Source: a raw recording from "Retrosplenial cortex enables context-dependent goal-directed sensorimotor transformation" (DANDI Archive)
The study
Thirsty head-fixed mice learn to lick for water within 1 s of a 3 ms single-whisker deflection, but only under one of two background noises (alternating every 20 trials); licking after a 10 ms tone is always rewarded. The collection was made to ask how context changes cortical activity flow from sensation to movement. Nobody chose this clip for its content; it may be uneventful.

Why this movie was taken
One of many sessions. Awake mouse RD039, left dorsal cortex through cleared skull, widefield, GCaMP6f in layer 2/3 excitatory neurons (line inferred); brighter means more population calcium, but blood volume also alters brightness. One dF/F panel, each pixel's 25th percentile subtracted, -1.3% (black) to +4.5% (white); no haemodynamic, motion or bleaching correction. Single cells unresolved. 200 frames, 0-29.85 s, 15 raw frames averaged each (about 0.15 s); 27.8 µm pixels. Anterior right, lateral up, midline at bottom; top right corner is outside the brain. Approximate positions (x, y %): whisker S1 (36,42), whisker S2 (34,26), tongue/jaw M1 (74,52), whisker M1/M2 (70,81), retrosplenial (43,90). Pink noise (whisker rewarded): whisker deflections at 2.9 and 22.1 s, no-stimulus trial at 13.1 s; no lick response in any. Other movements unlisted.

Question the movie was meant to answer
Does cortical brightness change around the whisker deflections or at other times, where, and in what order?

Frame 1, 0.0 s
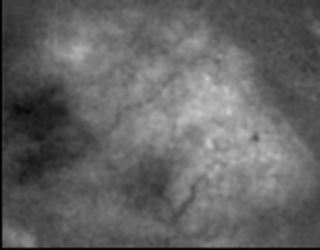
The tissue is the left dorsal cortex of an awake mouse, where GCaMP6f in layer 2/3 excitatory neurons reports their pooled calcium, with spikes and probably local neuropil both contributing. A whisker deflection normally sends signals through brainstem and thalamus to whisker S1. In other mouse studies, whisker S2 and whisker motor cortex follow within tens of milliseconds, and tongue/jaw motor cortex becomes active when the animal licks. The task asks how context controls that last step: here pink noise makes the whisker worth a lick, yet this mouse does not lick to either deflection. At about 0.15 s per frame, the first relay from S1 to S2 may be too fast to order.

No stimulus has come yet, so this is spontaneous, state-dependent activity. The cortex is already uneven: frontal sensorimotor cortex, including around tongue/jaw M1, sits above its own baseline, as does a posterolateral patch behind S2, possibly near auditory cortex. Posterior cortex, probably visual, is low, as is a smaller medial parietal area. Whisker S1 is intermediate and does not stand out. Facial movement or arousal could produce the frontal elevation, but blood volume could too, since the signal is uncorrected; the dark branching lines are surface vessels absorbing light.

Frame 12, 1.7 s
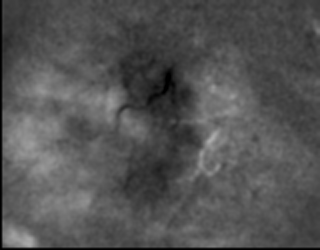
Before any whisker stimulus, the cortex runs through a spontaneous sequence. At 0.15 to 0.3 s a focal peak sits near mapped tongue/jaw S1, between whisker S1 and tongue/jaw M1. By 0.6 s activity is strongest behind whisker S1, the low posterior, probably visual, cortex has recovered, and a strip near retrosplenial cortex is up. Jumps this quick fit layer 2/3 calcium better than slow blood flow. Self-generated whisking or facial movement, or an arousal shift, could recruit these areas, but neither is recorded here. The succession may be a travelling wave or separate activations.

From about 1.1 s the frontal elevation fades and the medial parietal low zone deepens, while a second low zone opens separately in front of whisker S1 and S2 and is the deeper of the two by 1.7 s; posterior cortex stays raised. The surface vessel crossing the lateral zone darkens sharply, so dilation about a second after the early activity probably adds absorption to any real drop in firing. The thin bright vessel lines farther forward suggest a vascular or slight motion contribution too. Whisker S1 is left on an uneven, falling baseline.

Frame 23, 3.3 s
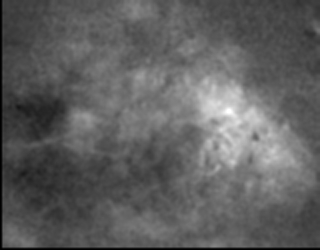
Lateral frontal cortex switches on before the whisker is touched, so this surge cannot have been started by the deflection. By about 2.1 s posterior, probably visual, cortex strengthens as the lateral somatosensory low zone partly recovers. By 2.7 s activity has risen around mapped tongue/jaw S1. Across the 2.9 s deflection it holds there and builds forward through tongue/jaw M1 by 3.3 s, while posterior cortex falls abruptly between 2.7 and 3.0 s. Facial movement or an arousal shift probably drives this exchange, though the stimulus could add to it. With no lick response, frontal activation alone does not signal licking.

Whisker S1 and S2 each rise by about 0.4% dF/F at 3.0 s, the first frame to begin after the deflection, and fall back by 3.15 s. Deflections evoke a focal S1-S2 pair in other mice (PMC8285666), so this may be a weak touch response; similar rises toward the midline, and ongoing steps as large, keep it uncertain. A small patch behind S1's mapped centre rises by 3.3 s, possibly a late response or ongoing activity. The earlier dark vessel largely fades by 2.2 s, so slight motion may have contributed as well as dilation.

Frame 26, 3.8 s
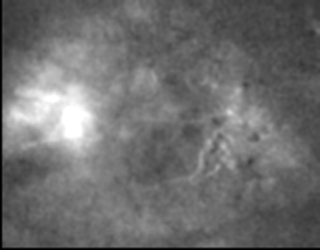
Activity shifts from frontal to posterior cortex. At 3.5 s the lateral sensorimotor strip in front of whisker S1 joins the frontal surge, possibly face or forelimb cortex recruited by movement. It is already waning at 3.6 s, and by 3.8 s the frontal elevation, including tongue/jaw M1, has largely collapsed, leaving vessel lines more conspicuous.

Meanwhile the small patch behind whisker S1 strengthens in place over about 0.5 s, then brightens steeply as neighbouring posterior, probably visual, cortex lights up in separate patches between 3.6 and 3.8 s. The patch leads, so excitation may spread backward from a parietal or higher visual area, although shared thalamic or arousal-related input could recruit each site separately. More medial posterior cortex stays low, so this is not a uniform rise.

Such speed favours layer 2/3 calcium over blood flow. Still rising about 0.9 s after the deflection, and outside the whisker S1 centre, the patch now looks less like a direct sensory response than ongoing network activity.

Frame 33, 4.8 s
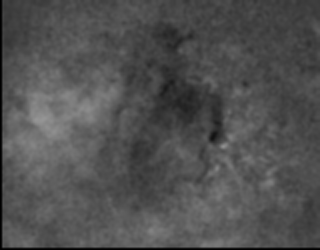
Two strong activations overlap, then subside at different speeds. Posterior, probably visual, cortex fuses from separate patches into one active domain, broadest at about 4.1 s. A compact focus switches on within one frame at 3.9 s, in front of the mapped whisker S1 and S2 centres, probably whisker or neighbouring face somatosensory cortex. This focal onset resembles a sensory response, but about 1 s after the deflection it more likely reflects self-generated whisking or facial contact, or spontaneous activity. By 4.2 s activity extends forward from it, while a medial band reaching retrosplenial cortex rises and stays high past the posterior peak.

Between 4.2 and 4.4 s the focus collapses within one frame, probably as firing drops and calcium is cleared, whereas posterior cortex declines over about half a second and remains modestly active at 4.8 s. A low zone appears around tongue/jaw S1, between whisker S1 and tongue/jaw M1, then reaches parietal cortex by 4.8 s. Its darkened vessels suggest delayed dilation, so absorption may exaggerate the neuronal decline.

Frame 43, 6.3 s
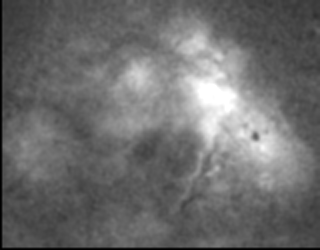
Frontal sensorimotor cortex surges again, 3.4 s after the deflection with no listed stimulus, so the drive is probably internal, from licking, face or forelimb movement or an arousal shift. It follows a partial recovery: the low zone shrinks to a focus in front of whisker S1 and S2 by 5.1 s, activity curves around that focus's medial and frontal sides at 5.3 to 5.6 s, then weakens by 5.8 s as posterior cortex regains a modest patch.

At 6.0 s a peak builds between whisker S1 and tongue/jaw M1. By 6.3 s it exceeds the display range, within a band running from lateral sensorimotor cortex through tongue/jaw M1 to frontal cortex. A smaller focus rises in front of the S1 and S2 centres, near the site active at 3.9 s, consistent with recurrent facial input, while medial parietal cortex stays low.

This steep rise favours calcium; paired light and dark vessel edges, present by 5.8 s, hint at slight brain motion, compatible with movement.

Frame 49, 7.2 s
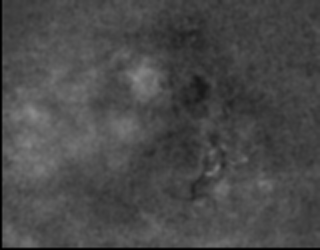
Frontal sensorimotor cortex ends its surge, and each active site is followed by a trough. The focus in front of whisker S1 and S2 fades by 6.5 s. Its territory is below its surroundings by 6.8 s and darkest at 7.0 s, while the frontal band, including tongue/jaw M1, dips slightly, peaks again at 6.6 s and weakens in steps. Between 7.0 and 7.2 s the band collapses, leaving a small low core just behind its former peak, and the focus switches back on inside its own trough.

A compact territory that refills within one frame is too fast for blood flow alone, so this trough probably reflects withdrawn firing. That weakens the earlier emphasis on dilation for low zones generally, though the darker medial frontal vessels here still suggest some dilation or motion. Adaptation or local inhibition after strong activity could produce such alternation, as could rhythmic facial input; whisker S1's mapped centre shows no dominant response. Posterior cortex stays modestly active throughout, so the shutdown is not cortex-wide.

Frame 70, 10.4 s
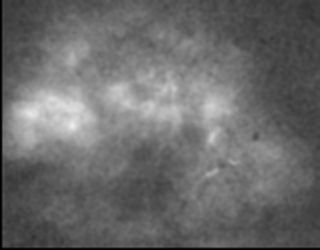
Activity jumps between sensorimotor sites, passes to posterior cortex, goes quiet, then returns at both ends together, with no listed stimulus. The focus in front of whisker S1 and S2 peaks at 7.4 s beside a frontal trough, and posterior, probably visual, cortex turns deeply low from 7.5 s. At 7.8 s a frontal band through tongue/jaw M1 flashes on for a single frame and is low again by 8.0 s, a brief burst rather than a sustained surge. Posterior cortex then recovers, and its domain peaks at 8.7 s beside a frontal trough. This front-back contrast occurs without a deflection, so it is probably intrinsic or linked to movement or arousal.

By 9.3 s both regions have subsided. The frontal band flashes again at 9.5 and 9.8 s while whisker S1 and medial parietal cortex stay low; such brevity favours calcium, or slight motion with a movement. At 9.9 s a focus rises in front of whisker S1. By 10.4 s S1 has joined an arc across sensorimotor cortex, and the posterior domain brightens strongly in nearly its 8.7 s outline, as if one cortical area were re-engaged. Medial parietal cortex stays lower. This joint activation shows that the opposition is not obligatory; shared arousal or movement input could drive both.

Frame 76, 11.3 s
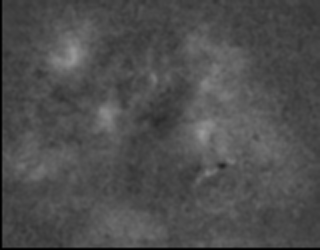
Activity passes from frontal to somatosensory cortex and briefly back before the joint activation breaks up, again with no listed stimulus. Frontal cortex peaks at 10.5 s, strongest just behind tongue/jaw M1, then drops within one frame. As it falls, the focus in front of whisker S1 and S2 strengthens and dominates at 10.8 s, while the medial band near retrosplenial cortex rises, as it did around 4.2 s. By 11.1 s the frontal band has partly recovered and a trough opens just in front of whisker S1, spreading by 11.3 s. One possibility is movement followed by facial sensory feedback, but intrinsic reciprocal activity between connected areas would look similar.

The posterior domain decays more gradually, over about half a second. In the quieter cortex at 11.3 s, small foci remain behind S2, possibly near auditory cortex, and behind tongue/jaw M1, while a new one appears at the medial-posterior edge of whisker S1's mapped centre. Local whisker-related activity can therefore probably arise without a deflection, though the map is approximate.

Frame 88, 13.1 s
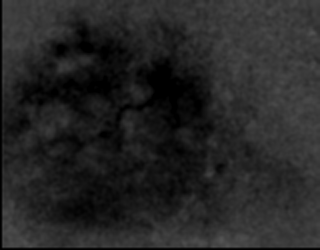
Cortex behind the frontal areas runs through a succession of activations, then enters its deepest quiet state so far. By 11.8 s the posterior, probably visual, domain and the patch behind S2 are active alongside a new focus near tongue/jaw S1, between whisker S1 and tongue/jaw M1. At 12.2 s a low core opens within the posterior domain, then refills by 12.4 s, suggesting separately controlled local networks, perhaps distinct visual areas. Medial parietal cortex toward retrosplenial joins from 12.0 s and is strongest at 12.4 s, when the sensorimotor focus has switched off.

By 12.8 s only a posterior patch remains clearly active, and the trough around whisker S1 is expanding. At 13.1 s the low zone spans most of posterior and somatosensory cortex, while frontal cortex is relatively spared. The decline begins before the no-stimulus trial, so it is ongoing activity. Probably firing falls after the near-synchronous activation, with delayed vasodilation adding absorption: the surface vessel across whisker S1 turns dark again, as after the first surge.

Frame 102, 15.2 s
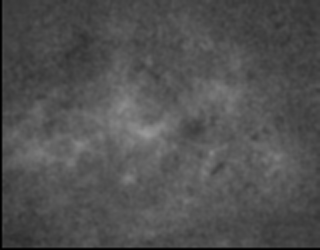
Cortex climbs out of its deep quiet state from front to back. By 13.5 s frontal cortex is recovering while the posterior, probably visual, domain reaches its broadest and deepest low. The posterior trough then shrinks unevenly, deepening again at 14.1 s, and most of it refills within one frame at 14.7 s; the remainder is gone by 15.2 s. A long low state ending this abruptly fits withdrawn firing that resumes suddenly, with vascular absorption a possible addition.

At 14.0 s a compact domain switches on in front of whisker S1 and S2. Its peak moves forward by about 1.4 mm in 0.3 s, and by 14.4 s that site has dimmed and activity is strongest around tongue/jaw S1, in a band reaching lateral sensorimotor cortex; tongue/jaw M1 rises only modestly. This could be spread within somatosensory cortex toward motor areas or successive movement-related input, and a brighter vessel edge hints at motion. Coming 1 s after a no-stimulus trial, it supports reading the similar 3.9 s focus as not needing a deflection.

By 15.2 s activity is moderate and diffuse, with a weak arc along whisker S1's medial-frontal side.

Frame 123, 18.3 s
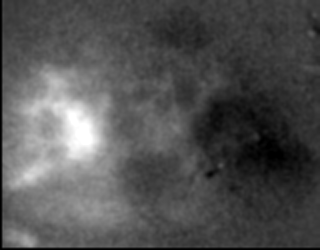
Activity passes from sensory to frontal cortex and back, ending in a strong posterior activation with no listed stimulus. At 15.6 s the patch behind S2, possibly near auditory cortex, is active alongside diffuse medial parietal cortex. By 16.2 s activity sits in the posterior domain and the recurrent focus in front of whisker S1 and S2. Both fade by 16.5 s; the focus then switches back on at 16.7 s as the posterior domain falls deeply. At 17.1 s a strong band lights up around tongue/jaw S1, between whisker S1 and tongue/jaw M1, possibly with movement. Posterior cortex refills from 17.3 s while that band is still bright, so the two overlap before the band wanes by 17.7 s and cortex around whisker S1 and S2 dips.

By 18.3 s the posterior domain saturates along its anterior edge, though it is smaller than at 4.1 s, while frontal cortex around and ahead of tongue/jaw M1 is deeply low. A dimmer core resembles the one at 12.2 s; the active rim may be higher visual areas around primary visual cortex. The opposition thus recurs but is not strict, probably reflecting internal state or movement, though blood volume could deepen the frontal trough.

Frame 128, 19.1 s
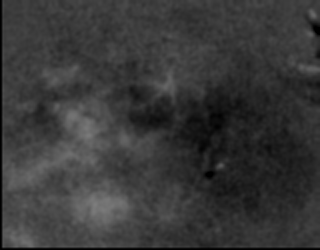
Activity moves from posterior into somatosensory cortex and dies out there without recruiting frontal cortex, again with no listed stimulus. As the posterior, probably visual, domain falls from its peak, two patches rise on the lateral and medial-frontal sides of the whisker S1 region by 18.5 s. By 18.6 s they form an arc around a dim core just in front of S1's mapped centre, joined to the posterior domain along its medial side. This could be spread through corticocortical connections, or successive facial or body input.

The arc then weakens, and at 18.9 s the recurrent focus in front of S1 and S2 flares for about one frame beside a deepening core. Such brevity favours calcium; the thin line left there at 19.1 s is probably a vessel.

Posterior activity decays over about 0.6 s, while a patch toward retrosplenial cortex outlasts it, as near 4.2 s. Frontal cortex recovers only partly, and the deepest trough shifts to between S1 and tongue/jaw M1. No frontal surge has accompanied this posterior decline so far.

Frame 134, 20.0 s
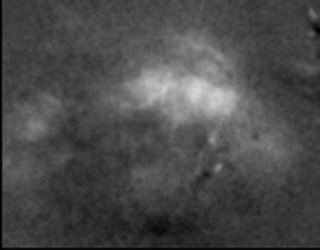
Sensorimotor cortex switches on strongly from a widespread low state, 2 s before the next deflection, so the drive is internal or from unlisted movement. By 19.4 s activity has fallen in front of whisker S1, behind S2 and between S1 and tongue/jaw M1. A weak rise at 19.5 s begins in part of that low territory; the recurrent focus in front of S1 and S2 joins at 19.6 s and dominates at 19.8 s. By 20.0 s the strongest activity has moved forward by about 1 mm in 0.3 s, to around tongue/jaw S1, while tongue/jaw M1 rises only modestly. As at 14.0 to 14.4 s, this could be spread from somatosensory toward motor cortex or facial movement with its feedback.

Posterolateral cortex keeps a compact trough until 19.5 s, refills by 19.8 s and holds a modest patch near the same place at 20.0 s, so release from suppression may be local. Such speed favours calcium. This surge follows the posterior decline only after a delay of about 0.7 s.

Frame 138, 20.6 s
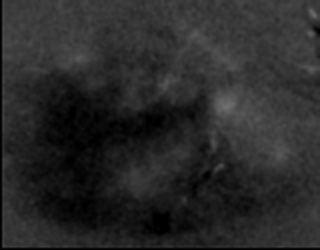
The cortex ends its surge in two steps: frontal sensorimotor activity drains away first, then much of posterior and somatosensory cortex goes quiet almost together. By 20.1 s the band from in front of whisker S1 to behind tongue/jaw M1 has weakened sharply. At 20.3 s the recurrent focus in front of S1 and S2 rebounds briefly, as does a posterolateral, probably visual, patch. Activity may thus have returned to sensory cortex, perhaps through facial feedback.

By 20.4 s a trough opens along that focus's medial-frontal edge. Within one frame, at 20.6 s, deep lows span posterior cortex, whisker S1 and the retrosplenial side, while medial parietal cortex is less affected. Frontal cortex stays relatively spared, with a small focus behind tongue/jaw M1, and the lateral margin hardly changes, arguing against a light-level drop. Speed alone does not prove a neuronal cause, since blood volume or motion can lower the whole field this fast. The patchiness favours synchronised withdrawal of firing, perhaps like the large slow fluctuations of quiet wakefulness (PMC6331430). It resembles 13.1 s but begins faster, 1.5 s before the deflection.

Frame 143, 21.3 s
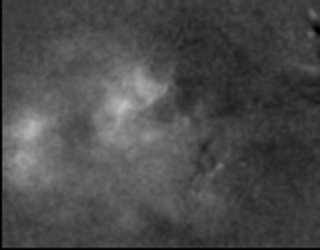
Sensory cortex comes out of the shared pause while frontal cortex goes down, repeating the front-back opposition with no listed stimulus. Medial parietal cortex, least affected by the pause, recovers first. By 21.0 s it is active along with a strip medial-frontal to whisker S1. The deepest trough meanwhile contracts into posterior, probably visual, cortex and persists there until 21.0 s, so local networks seem to leave the silent state at different times.

At 21.1 s the recurrent focus in front of S1 and S2 switches on. By 21.3 s activity includes whisker S1's mapped centre, and two posterior patches light up around the former trough's far edge. Rebound firing, spread between connected areas, or self-generated whisking could explain this; calcium fits the speed.

The focus behind tongue/jaw M1 is gone by 20.7 s, and a low zone forms between it and S1, so the frontal sparing was brief. Whisker S1 is thus active about 0.8 s before the deflection, and its activity alone cannot identify a touch response.

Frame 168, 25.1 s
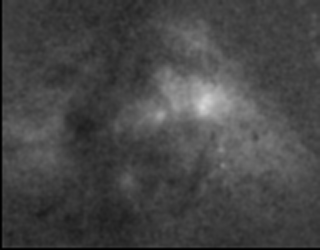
The second whisker deflection reaches an already quiet cortex and is followed by a brief, small rise in whisker S1. By 21.9 s activity has collapsed around S1, with the deepest trough just in front of its mapped centre, and only posterior patches remain. At 22.2 s, the first frame to begin after the deflection, S1 rises by about 0.8% dF/F, strongest at its mapped centre, together with S2 (about 0.6%) and cortex in front of them; about half is gone by 22.4 s. This resembles the S1-S2 pair that deflections evoke in other mice (PMC8285666) and the weaker rise at 3.0 s, and the no-stimulus trial shows none, so a weak touch response is likely, though ongoing activity can step this far. Tongue/jaw M1 barely follows.

At 22.5 s a small focus appears behind and medial to S1, and by 23.1 s a broad posterior, probably visual, domain is active around it. The first deflection was followed by a similar patch at the same delay, so a late stimulus contribution is possible, but this domain also activates without touch.

That domain is deeply low by 23.9 s, then active again by 24.3 s. The focus in front of S1 and S2 peaks at 24.6 s, and by 25.1 s similarly strong activity lies farther forward, around tongue/jaw S1, as posterior activity wanes. This forward shift, 3 s after touch, is probably internal or movement-related.

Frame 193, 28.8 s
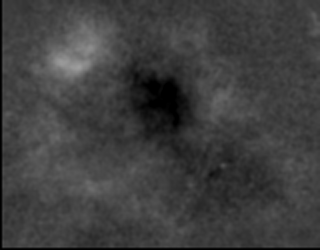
Activity alternates between posterior and sensorimotor cortex, and the zone in front of whisker S1 and S2 switches on and off repeatedly before it shuts down. After the frontal surge wanes at 25.6 s, activity remains near S1's medial-frontal side. By 26.3 s two posterior, probably visual, patches are active beside a trough between S1 and tongue/jaw M1. From 27.0 s the posterior domain is deeply low. Meanwhile the zone in front of S1 and S2 brightens at 26.4, 26.7, 27.2, 27.6 and 27.9 s, dipping between, and its peak shifts by up to about 1 mm; it is brightest at 27.2 s, near its front. Neighbouring face or whisker territories may thus take turns, perhaps driven by rhythmic facial movement, but none is recorded. A weaker medial frontal band between tongue/jaw M1 and whisker M1/M2 rises too, most at 27.6 s; vessel lines there hint at motion.

By 28.2 s an arc links posterior cortex, this zone and cortex beside tongue/jaw M1. At 28.5 s the patch behind S2, possibly auditory, lights up within one frame as the zone becomes a trough, deepest by 28.8 s while the patch already weakens. As at 7.0 s, local inhibition or adaptation could withdraw firing; about 6 s after touch, this is probably ongoing activity. The darker medial frontal vessels allow some dilation.

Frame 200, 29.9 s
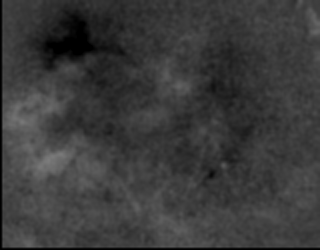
Activity moves from the patch behind S2 into the posterior, probably visual, domain, and the patch's own territory then falls silent. The patch fades through 29.1 s; by 29.4 s most of its area is a trough, while the posterior domain rises broadly, peaking near 29.6 s. The domain then decays from its anterior side, leaving posterior and medial patches at 29.9 s as the trough deepens. Adaptation or local inhibition could silence the recently active site, as proposed for the focus in front of S1 and S2, which only partly refills by 29.6 s, mainly along its front edge. Opposite changes in neighbouring areas favour calcium, though dilation could deepen the persistent trough.

Frontal cortex changes little, so posterior activation need not oppose a frontal surge. Coming over 7 s after touch, this activation weakens the case for a late stimulus contribution at 23.1 s. Across the clip, ongoing activity dominates: each deflection is followed by a brief rise in whisker S1 and S2, weak at 3.0 s and clearer at 22.2 s, that is no larger than many spontaneous steps, and no S1-to-motor sequence can be resolved.

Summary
Layer 2/3 excitatory neurons in this awake mouse's dorsal cortex cycle through regional activations, mostly without a listed stimulus. Their pooled calcium follows firing driven by thalamic input, corticocortical connections and arousal; uncorrected blood volume, slight motion and a slow decline over the first 10 s add to the signal. Frontal sensorimotor surges, usually strongest around tongue/jaw S1, begin near 2.7, 6.0, 10.4, 14.1, 17.1, 19.8 and 24.9 s. Frontal and posterior, probably visual, cortex sometimes oppose each other (3, 8.7, 18.3 s), yet are active together at 10.4 s and overlap at 17.4 s; across the clip their levels are essentially uncorrelated. The zone in front of whisker S1 and S2 recurs, sometimes before activity shifts forward. Much of posterior and somatosensory cortex goes quiet at 13.1 and 20.6 s, then recovers area by area. By 29.9 s modest posterior activity remains beside a deep trough behind S2. Fast focal changes favour calcium, but slower or field-wide lows could include blood volume. Movement or internal state probably drives much of this; neither was measured.

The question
Partly. Cortical brightness changes at many times, and a small part of it probably reflects the whisker. In the first frame to begin after each deflection, whisker S1 and S2 rise together for about one frame: about 0.4% dF/F at 3.0 s, and about 0.8% (S1) and 0.6% (S2) at 22.2 s. Their shape resembles touch responses in another mouse of this dataset, and no such step follows the no-stimulus trial. Spontaneous steps can be as large, so one deflection proves nothing; the pair together is suggestive. Frontal cortex was already rising by 2.7 s and spread through tongue/jaw M1 by 3.3 s; posterior cortex followed at 3.6–4.1 s. After 22.1 s, a patch behind S1 rose at 22.5 s, posterior cortex was active by 23.1 s, and activity near tongue/jaw S1 peaked about 25.1 s. These later events also occur without touch, so cause is not established. About 0.15 s sampling cannot order S1 and S2. No lick response occurred, so lick-related activity and context remain untested.

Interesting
1. Shared pauses end locally. After 20.6 s, medial parietal cortex recovers first while posterior cortex stays low until 21.0 s; after 13.1 s, recovery runs front to back and most of the posterior trough refills abruptly at 14.7 s. Local networks may leave a low-firing state separately. Synchrony is fairly clear, the neuronal cause moderately so: a calcium-insensitive recording from this dataset also shows field-wide falls as fast, though more even. Test with haemodynamic correction, pupil tracking and multi-site electrodes.

2. The zone in front of S1 and S2 precedes activity around tongue/jaw S1 at 14.0–14.3, 16.7–17.1, 19.7–20.0 and 24.6–25.1 s, with the peak moving 1 to 1.4 mm in 0.3 s in two of these. The order reverses at 6.2–6.3 and 10.5–10.7 s, so there is no fixed direction. It could be recruitment between face areas, or movement and its feedback. Confidence in the order is moderate, in the mechanism low. Test with sensory mapping, facial video and brief optogenetic silencing.

3. Active territories later become troughs: this zone at 7.0 and 28.5–28.8 s, and the patch behind S2 at 29.4–29.9 s. Adaptation or local inhibition could cause this; confidence is low to moderate, especially for the longer-lasting trough behind S2, where dilation is plausible. Test with interneuron imaging, electrophysiology and a calcium-independent reference wavelength.

